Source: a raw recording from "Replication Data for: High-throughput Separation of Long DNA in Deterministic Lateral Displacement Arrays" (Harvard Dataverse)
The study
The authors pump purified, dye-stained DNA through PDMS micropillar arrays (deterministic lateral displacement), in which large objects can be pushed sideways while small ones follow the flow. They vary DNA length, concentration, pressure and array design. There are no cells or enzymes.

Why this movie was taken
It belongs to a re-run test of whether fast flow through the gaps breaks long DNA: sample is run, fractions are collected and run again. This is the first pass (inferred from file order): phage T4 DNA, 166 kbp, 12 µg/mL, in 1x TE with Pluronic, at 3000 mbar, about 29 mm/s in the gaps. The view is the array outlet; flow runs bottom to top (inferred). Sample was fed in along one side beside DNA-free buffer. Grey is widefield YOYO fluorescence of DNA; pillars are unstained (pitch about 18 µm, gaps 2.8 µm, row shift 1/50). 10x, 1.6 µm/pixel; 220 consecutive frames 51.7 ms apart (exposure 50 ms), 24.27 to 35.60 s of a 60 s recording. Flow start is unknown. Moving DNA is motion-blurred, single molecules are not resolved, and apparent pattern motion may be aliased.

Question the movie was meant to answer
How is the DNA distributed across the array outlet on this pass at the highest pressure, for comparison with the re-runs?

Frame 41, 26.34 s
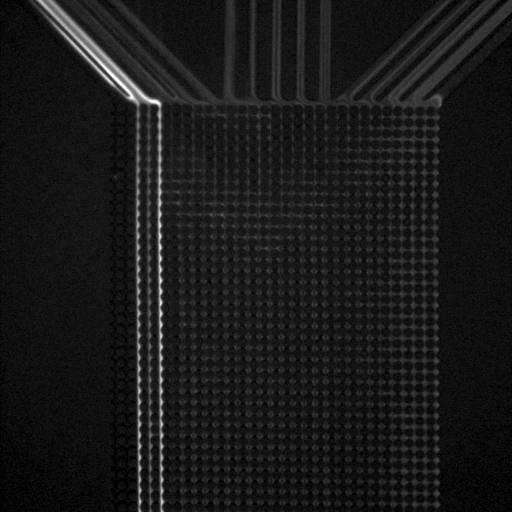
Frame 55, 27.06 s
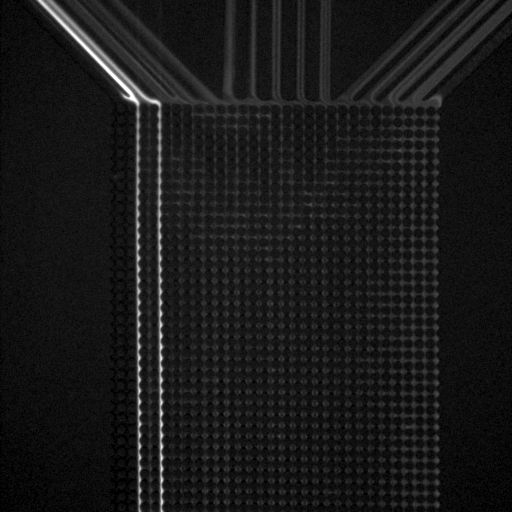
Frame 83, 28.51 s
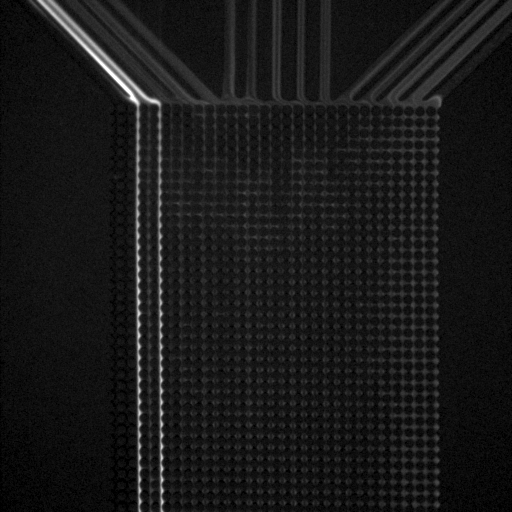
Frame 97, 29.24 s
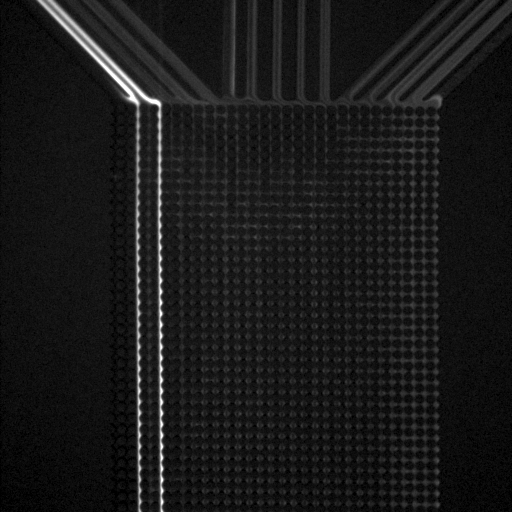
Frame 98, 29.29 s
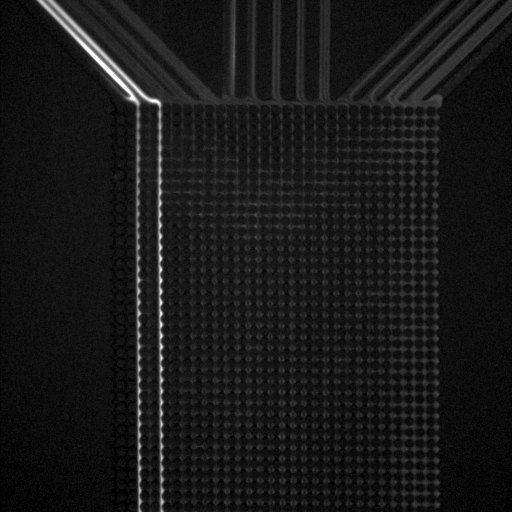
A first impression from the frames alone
Recurrent hook that opens into a loop, is drawn into a second strand and collapses while its feeding lane stays fixed. Seen: a hook repeatedly extends into fluid that otherwise carries little DNA. Large loops or strands are seen at 26.18-26.34, 29.39-29.44 and 34.20-34.25 s, with smaller ones between. The outer lane inside the array does not move, and the earlier analysis found strand strength unrelated to that lane's signal. Established: from the stated gap and speed, with water-like viscosity assumed, the Reynolds number in the gap is well below 1, so inertial vortex shedding is not expected. Inference: elastic stress in stretched T4 may destabilise the turning flow around the last pillar, at a concentration far below the 400 µg/mL of the λ DNA pillar-array waves cited in the notes. Fluctuating outlet pressure, or a fibre or defect at that pillar, could look similar.

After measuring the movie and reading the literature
DNA intermittently spills around an outlet divider wall
Where a concentrated DNA stream meets the rounded end of a wall between two outlet channels, DNA repeatedly brightens at the wall's end and spills along its far side, and in 5 of 18 sudden fadings a separate piece is seen leaving, while the stream feeding it stays in place.

What could not be tested comes first: no tracer, DNA-free, low-pressure or high-speed recording was available, so the cause is open.

The first reader saw a real, irregular event but misread its setting. Both re-runs show solid PDMS ribs with rounded ends between outlet channels. In the main movie the same fixed dark strip lies inside the 'loop'. The hook is DNA passing round a divider tip, and the second strand is DNA in the neighbouring outlet channel. The feeding lane stays within 0.06 px SD and its brightness does not predict the strand (rho 0.01).

I first read this as a regular cycle of build-up and release. A further test narrowed that. Of 18 sudden fadings, 5 released a visible separate segment, against 2 of 139 control frames; only 3 followed multi-step growth. Sudden rises were equally frequent (18), so there is no general slow-build, fast-collapse cycle. The clearest event, frames 37-42, does grow exponentially and detach, but it is one event.

Speed also gives a weaker argument than I first made. The front moves at 0.25-1.4 mm/s while array lanes run at about 15-20 mm/s. DNA on the other face of the same rib, however, moves at only about 2.6 mm/s (rough, clipped signal). Slow flow beside a wall may explain much of the delay.

Held masses are seen more plainly in re-run 2.1: two bright masses linger at two divider or wedge tips, then leave and accelerate, while streams around them change every frame. One first stepped back towards the tip, which simple sliding does not explain. In the main movie one bright ring round a pillar and one mass at a pillar exit also suggest draping.

I put transient T4 bundles catching on the tip at about 40%, an elastic instability or dead-zone washing at 30%, and passive flicker of the dividing streamline at 25%. These may overlap.

Imaging limits matter. Widefield light sums the channel depth, so wall-hugging and mid-depth DNA cannot be separated. The 50 ms exposure averages material crossing most of the view, so a bright blurred strand may be many molecules in passing. The bright inner strand is clipped, and 11.3 s of 60 s were seen. These could alter apparent shapes and speeds, but would not create a strand that comes and goes on one side of a fixed rib.

The source reports stream instabilities, entanglement and viscoelasticity. The nearest opened paper, PMC10603618, describes DNA gathering and vanishing beside pillars. What remains new is the place: an outlet divider, with spill into the next outlet.

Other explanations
1. Elastic instability at the divider: a DNA-rich dead zone fills and washes out, or the dividing streamline fluctuates. About 30%; not exclusive of bundles. For: authors report viscoelastic instabilities at low Re; later papers describe dead-zone build-up and washing; the backward step in re-run 2.1 could fit unsteady flow. Against: no threshold or velocity data; nothing here tests it.
2. Passive splitting: a lane close to the dividing streamline, with small neighbour-lane changes and slow wall-hugging fluid. About 25%. For: lane x=149 rho -0.27; lane-exit position rho -0.19, and -0.26 for frame-to-frame changes; slow near-wall speeds; no build/collapse asymmetry. Against: at the 18 fadings no lane brightness or exit position changed detectably (p 0.11-0.91), though 18 events give little power; 5 separate segments.
3. Pump or outlet-pressure fluctuation: about 3%. Array total CV 1.9%, rho 0.06; but correlations with centroids in five central outlets are mixed in sign (-0.43, 0.26, -0.39, -0.16, 0.19), so shared slow changes are not excluded.
4. Permanent fibre or defect: about 2%. The strand all but disappears (frames 194-195).
5. Inertial shedding: not expected, Re about 0.1.

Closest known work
Nearest opened: PMC10603618 (passages): DNA accumulates in vortices beside pillars, which entangle and vanish before a wave passes, likened to dead-zone build-up and washing. Same: DNA gathered and lost at an obstacle at low Re. Differs: triangular pillars, device-wide waves. Left as new: only the place, an outlet divider tip, with spill into the next outlet; the build-and-release cycle itself is not established here.
PMC9611613 (source, opened): same device; stream instability and postulated entangled super-molecules; not divider retention.
PMC10893274 (opened, passages): stagnation zones precede other effects; cites dead-zone washing by Kawale et al. in polyacrylamide.
PMC5018825 (abstract only): elastic instability at a stagnation point in synthetic polymer.
PMC9709659 (abstract only): wormlike micelles past a cylinder, asymmetric flow.
Hooking of single DNA on posts is known to me from memory; three searches returned no such paper.

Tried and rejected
Loop or vortex in open fluid: rejected, a solid divider lies inside it. Regular slow build and sudden collapse: tested and not supported (18 falls, 18 mirrored rises, skew p 0.68). Downstream rise after fadings (8.0 vs 2.3, p 0.012) is carried largely by a few events (frames 41, 53 and 194 gave +47, +22 and +49), so it is not general. Periodicity: no dominant frequency. Control by feeding-lane brightness: rho 0.01. Splicing or drift: no repeated frames, lane drift below 0.01 px. A z>8 outlier map found the re-run masses but largely missed the recurrent hook, so it was not used for counting. Two scripts failed.

